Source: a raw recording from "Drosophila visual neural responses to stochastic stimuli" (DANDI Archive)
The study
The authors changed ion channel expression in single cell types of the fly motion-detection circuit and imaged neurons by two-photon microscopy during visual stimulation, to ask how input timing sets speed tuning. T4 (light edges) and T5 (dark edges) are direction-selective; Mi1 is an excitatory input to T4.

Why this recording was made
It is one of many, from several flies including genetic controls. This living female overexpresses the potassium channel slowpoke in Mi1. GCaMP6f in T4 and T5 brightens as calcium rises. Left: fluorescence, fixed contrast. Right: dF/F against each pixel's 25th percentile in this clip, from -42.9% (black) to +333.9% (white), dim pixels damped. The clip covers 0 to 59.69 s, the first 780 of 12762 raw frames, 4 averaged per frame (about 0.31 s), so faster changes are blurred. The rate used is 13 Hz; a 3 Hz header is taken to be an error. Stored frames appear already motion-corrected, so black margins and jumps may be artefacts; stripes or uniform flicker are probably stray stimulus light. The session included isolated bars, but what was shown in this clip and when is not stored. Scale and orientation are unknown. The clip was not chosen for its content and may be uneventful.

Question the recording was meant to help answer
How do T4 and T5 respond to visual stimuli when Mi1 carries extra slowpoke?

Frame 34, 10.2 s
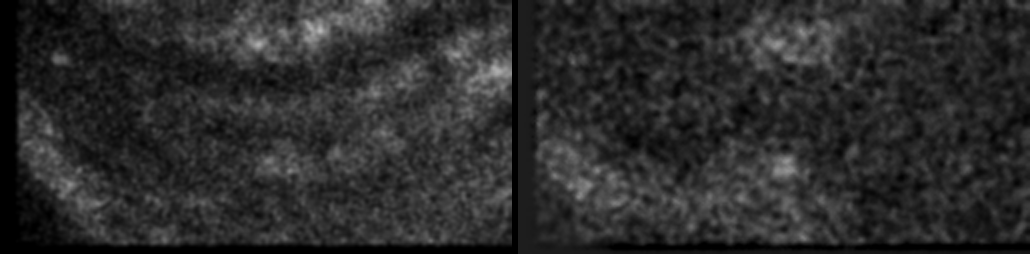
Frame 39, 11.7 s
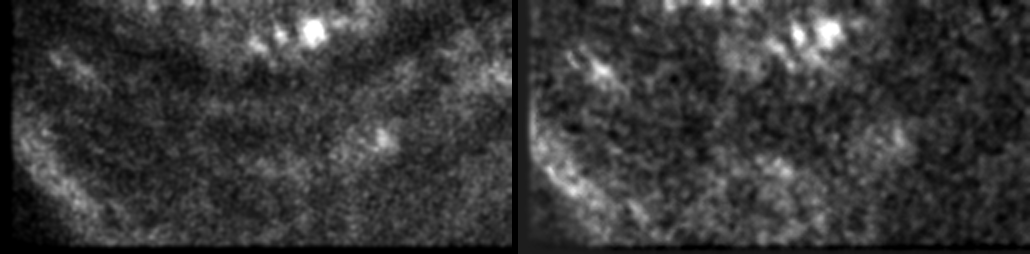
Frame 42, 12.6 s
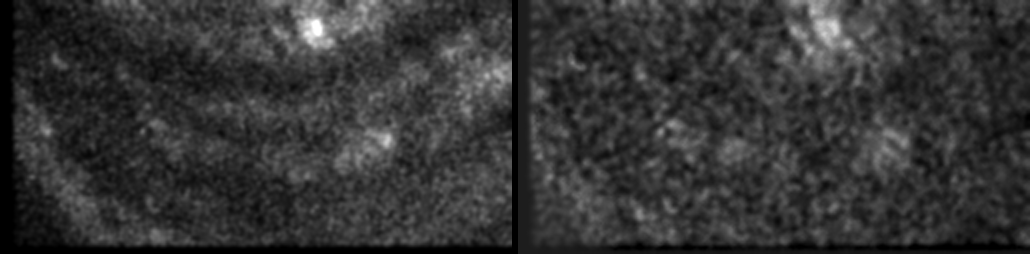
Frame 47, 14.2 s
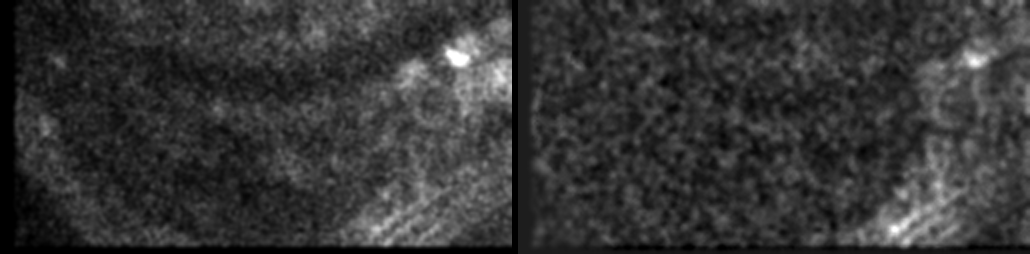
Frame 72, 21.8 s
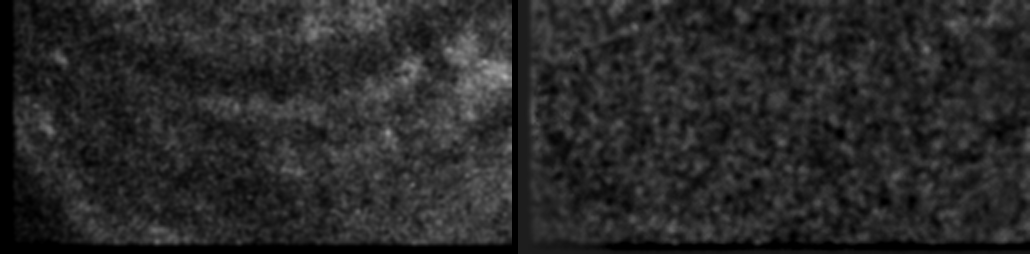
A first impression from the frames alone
Two response classes: the edge band joins only in windows near 9 to 12, 33 to 35 and 57 to 60 s, while upper and central sites join in both classes. Seen: the edge band roughly doubles or triples near 11.7, 34.5 and 59 s, but shows no convincing rise at 23 to 27 s or 46 to 49 s, when the upper band and central patch respond clearly. The first two edge-band windows are followed by a higher even background and the other two by a lower one. Established: T4 dendrites lie in the medulla, T5 dendrites in the lobula, and both send terminals to the same lobula plate layers. Inference: the edge band could hold compartments of one polarity only (perhaps T4), and sites active in both classes could be lobula plate terminals where T4 and T5 converge. That would separate T4 from T5 functionally despite their shared indicator, which the study question needs. Different stimulus positions or directions could also explain the split.

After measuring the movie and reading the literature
Fly motion-cell edge band prefers brightening over darkening
In a fly's visual brain, a strip of motion-cell processes at the tissue edge lit up strongly in all three brightening events and only weakly in both darkening events, as expected if light-edge cells dominate it, although other parts of the same picture showed a similar preference.

T4 and T5 cells carry the same indicator here. T4 has dendrites in the proximal medulla and answers light edges; T5 has dendrites in the lobula and answers dark edges; both send terminals to the lobula plate. The first reader proposed that a band at the lower-left edge follows one polarity only. The decisive test, a T4-only or T5-only recording, is not available, nor is a stimulus log.

What is seen is a preference. Light leaking into a dark corner rises, falls, rises, falls and rises again. The band responds more in 3 of 3 brightening than in 2 of 2 darkening events: 0.97 and 1.30 in the two complete brightening events, 0.20 and 0.20-0.37 in the darkening ones, 0.14 at most in quiet windows. Five events alone are weak evidence, so I drew a strip inside the tissue boundary by a rule blind to responses. Both brightening events beat both darkening events in 6 of 6 movies, and the strip was more ON-biased than the rest of the field in 6 of 6. One movie is near its motion noise, leaving four usable repeats in five other flies. Both slo controls show the bias, so slowpoke in Mi1 is not needed.

Several results cut the other way. The band is not ON-only: a rise at 49.5-51 s was missed. It is not unique: strips elsewhere match or exceed it in 2 of 6 movies, and 4 of 6 fields are ON-biased overall. The central patch mixes ON-preferring parts with a patch answering darkening, so T4-T5 convergence is not shown; blurred mixing is enough.

Direction was the main rival. Activity order suggests the first pair of events swept one way and the second pair the other, in 5 or 6 of 6 movies, though the main movie has no clear whole-field order in its second brightening event. There, the lower arc reversed between the two brightening events while the band answered both. That favours polarity. Yet in 2 of 6 movies, opposite-polarity events with the same apparent direction were the more alike, so direction or position also matters.

Averaging four frames cannot create the split, but it blurs timing, and the 60 s excerpt limits the events. T4 dominance (about 0.75) and medulla dendrites (about 0.55) are inferences; fibres or axons remain possible. Polarity sorting of T4 and T5 is established, nearest in PMC5582866; nothing beyond this example is new. The source paper could not be opened.

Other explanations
1. Direction or position, not polarity (about 0.1). Against: the band answers both ON events, of opposite apparent order, more than either OFF event. For: direction is inferred from the neural responses themselves, main ON2 has no clear whole-field order, and same-direction events of opposite polarity resemble each other most in 2 of 6 movies.
2. Generic ON bias of the field or stronger effective light stimulus, not a special compartment (about 0.2). For: rest of field PI positive in 4 of 6; slid strips equal or exceed the edge in 2 of 6. Against: edge strip exceeds rest of field in 6 of 6.
3. Stray light (about 0.01). The band returns near baseline while background stays high; background was regressed out.
4. Motion at the tissue border or processing (about 0.05). Position-tracked band keeps ON above OFF (1.44, 1.85 vs 0.31, 0.71). Four-frame averaging blurs timing below 0.31 s and the 60 s excerpt leaves few events; neither makes a polarity split, but blur mixes neighbouring cells and could make false 'both-class' sites. The dF/F panel was not used for the numbers.
5. T4 axons, chiasm fibres or ON terminals rather than dendrites (about 0.3): fine fibres light up beside the band at 33-34 s.
6. A slowpoke effect (under 0.05): the ON bias is present in both slo controls (PI +0.88, +0.65).

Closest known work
Nearest: PMC5582866 (opened, passages). Same: T4 answers ON and has dendrites in the proximal medulla, T5 answers OFF with dendrites in the lobula, both end in four lobula plate layers; T4 and T5 sharing an indicator are told apart by stimulus polarity. Differs: telescopic column stimuli, no slowpoke. Left as new: only this example in these recordings.
PMC4496578 (opened, passages): review with M10/Lo1 anatomy and ON/OFF split, citing Maisak et al. 2013, which I did not open.
PMC5737883 (opened, passages): calcium imaging of T4 and T5 dendrites; ON- and OFF-selective; reverse-phi stimuli.
PMC8371135 (opened, passages): T4/T5 dendrites ON/OFF, T5 dendrites imaged in the lobula, contrast-opponent inputs.
PMC5047565 (opened, passages): T4/T5 terminals as direction map; no dendritic polarity comparison in the passages read.

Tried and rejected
Stray light as cause: rejected. Border motion as cause: rejected for the main split, but the late OFF rise survived tracking and was kept. Direction as sole cause: disfavoured, not excluded. Hand-drawn bands chosen after seeing the maps were circular, so a response-blind strip and slid-strip comparison were run: the bias held, its uniqueness did not. Claim that OFF events share one pattern: failed in 4 of 6. Claim of near-identical luminance timing in all flies: softened, automatic traces correlate 0.21-0.65, and imperfect background traces also weaken the regression in those movies. Failed runs: checks, redone as 8 and 21.

